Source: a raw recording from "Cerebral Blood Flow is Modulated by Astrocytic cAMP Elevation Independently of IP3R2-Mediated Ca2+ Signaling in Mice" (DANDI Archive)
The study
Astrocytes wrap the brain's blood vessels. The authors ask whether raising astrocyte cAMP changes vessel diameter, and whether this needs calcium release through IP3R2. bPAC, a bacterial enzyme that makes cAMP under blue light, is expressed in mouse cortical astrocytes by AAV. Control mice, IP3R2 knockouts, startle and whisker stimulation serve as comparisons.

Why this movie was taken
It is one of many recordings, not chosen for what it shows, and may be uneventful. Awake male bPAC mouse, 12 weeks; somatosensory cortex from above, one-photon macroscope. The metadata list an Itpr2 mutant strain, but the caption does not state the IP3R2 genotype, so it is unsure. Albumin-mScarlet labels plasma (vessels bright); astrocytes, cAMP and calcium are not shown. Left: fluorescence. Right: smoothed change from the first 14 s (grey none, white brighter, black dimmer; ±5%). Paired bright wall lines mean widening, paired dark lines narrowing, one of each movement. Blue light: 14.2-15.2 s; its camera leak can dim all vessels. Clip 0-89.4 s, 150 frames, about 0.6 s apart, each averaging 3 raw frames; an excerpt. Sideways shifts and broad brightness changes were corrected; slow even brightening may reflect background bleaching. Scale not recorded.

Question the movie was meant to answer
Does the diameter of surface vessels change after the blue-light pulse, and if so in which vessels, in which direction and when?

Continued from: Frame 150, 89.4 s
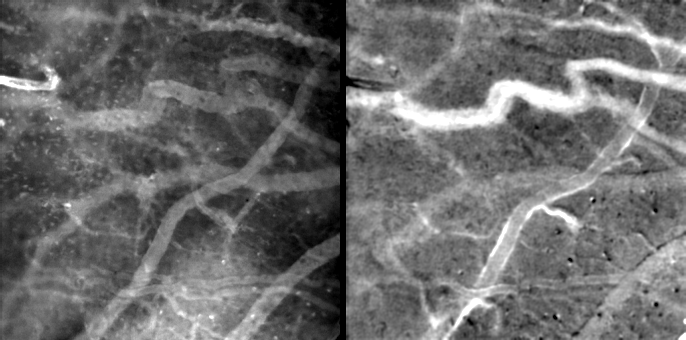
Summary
Smooth muscle sets the calibre of pial arteries, while labelled plasma brightens vessels and unlabelled red cells displace it. The movie shows both kinds of change. From before the pulse to the end, small vessels and the winding, probable vein swing across their whole width as blood composition changes. The vein surges at 12.6, 35.4, 71.4 and 89.4 s and often carries unmixed streams from a tributary. Because similar surges preceded the light at 14.2 s, they need no astrocyte cAMP.

The oblique, presumed artery dilates in repeated, brief episodes from a steady resting calibre, and the first come before the light: about 11-12% in its lower stretch at 3.0 s and 6.6-9.0 s. It returns to rest by 12.6 s and stays there, apart from a small rise at 23.4 s. It then widens by about 16% at 34.2-34.8 s, 19% at 44.4 s, 8% at 58.8 s, 12% at 70.2 s and 22% at 88.8 s, still wide when the recording ends. The veins do not widen with it. Its dark walls between episodes mark resting calibre, because the comparison average included the early dilations. Spontaneous vasomotion or arousal could explain all episodes.

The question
This movie shows no diameter change that can be tied to the pulse. In the first eight seconds after it the presumed artery keeps its pre-pulse calibre, and no sustained widening or narrowing follows. The later dilations, starting about 19, 29, 54 and 73 s after the pulse, are mostly larger than those before it, but the early episodes show that light is not needed for them. Veins and other small vessels mainly change composition. In other recordings, an artery of the same mouse widened by about 18% within two seconds of the pulse, but one in a control mouse also widened by about 9%, so even prompt dilation need not come from bPAC. One pulse here, an uncertain IP3R2 genotype and no behavioural record cannot attribute the late dilations to cAMP.

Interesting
1. Tributary blood seems to run beside the main stream of the winding vein without mixing (57.0-57.6, 61.2, 70.2 s). This could mean that neighbouring venous territories drain blood of different haematocrit. I am fairly confident of the streams, less so of haematocrit. Fast imaging of labelled red cells and plasma together would test it.

2. Separate small vessels swing with a period near 2.9 s, clearest in the fine central branch, each at its own phase (similar patterns at 54.6, 57.6, 78.0 and 84.0 s). A vein in a control mouse swings about every 3.3 s, so bPAC is not required. Breathing or pulsation may shift how red cells divide at branches, but slow sampling may alias a faster rhythm and even reverse apparent flow. Faster imaging with respiration and heartbeat recorded would test this.

3. The artery's short side branch brightens in step with its calibre, while a fine vessel crossing beside it follows the faster swings; the winding vein tends to surge about 1.2 s after the artery widens. Shared arterial relaxation that raises flow and alters venous blood would explain this. Confidence is moderate. Two-photon diameter and flow measurements with a smooth-muscle label, pupil tracking and no-light trials would separate arousal from cAMP.

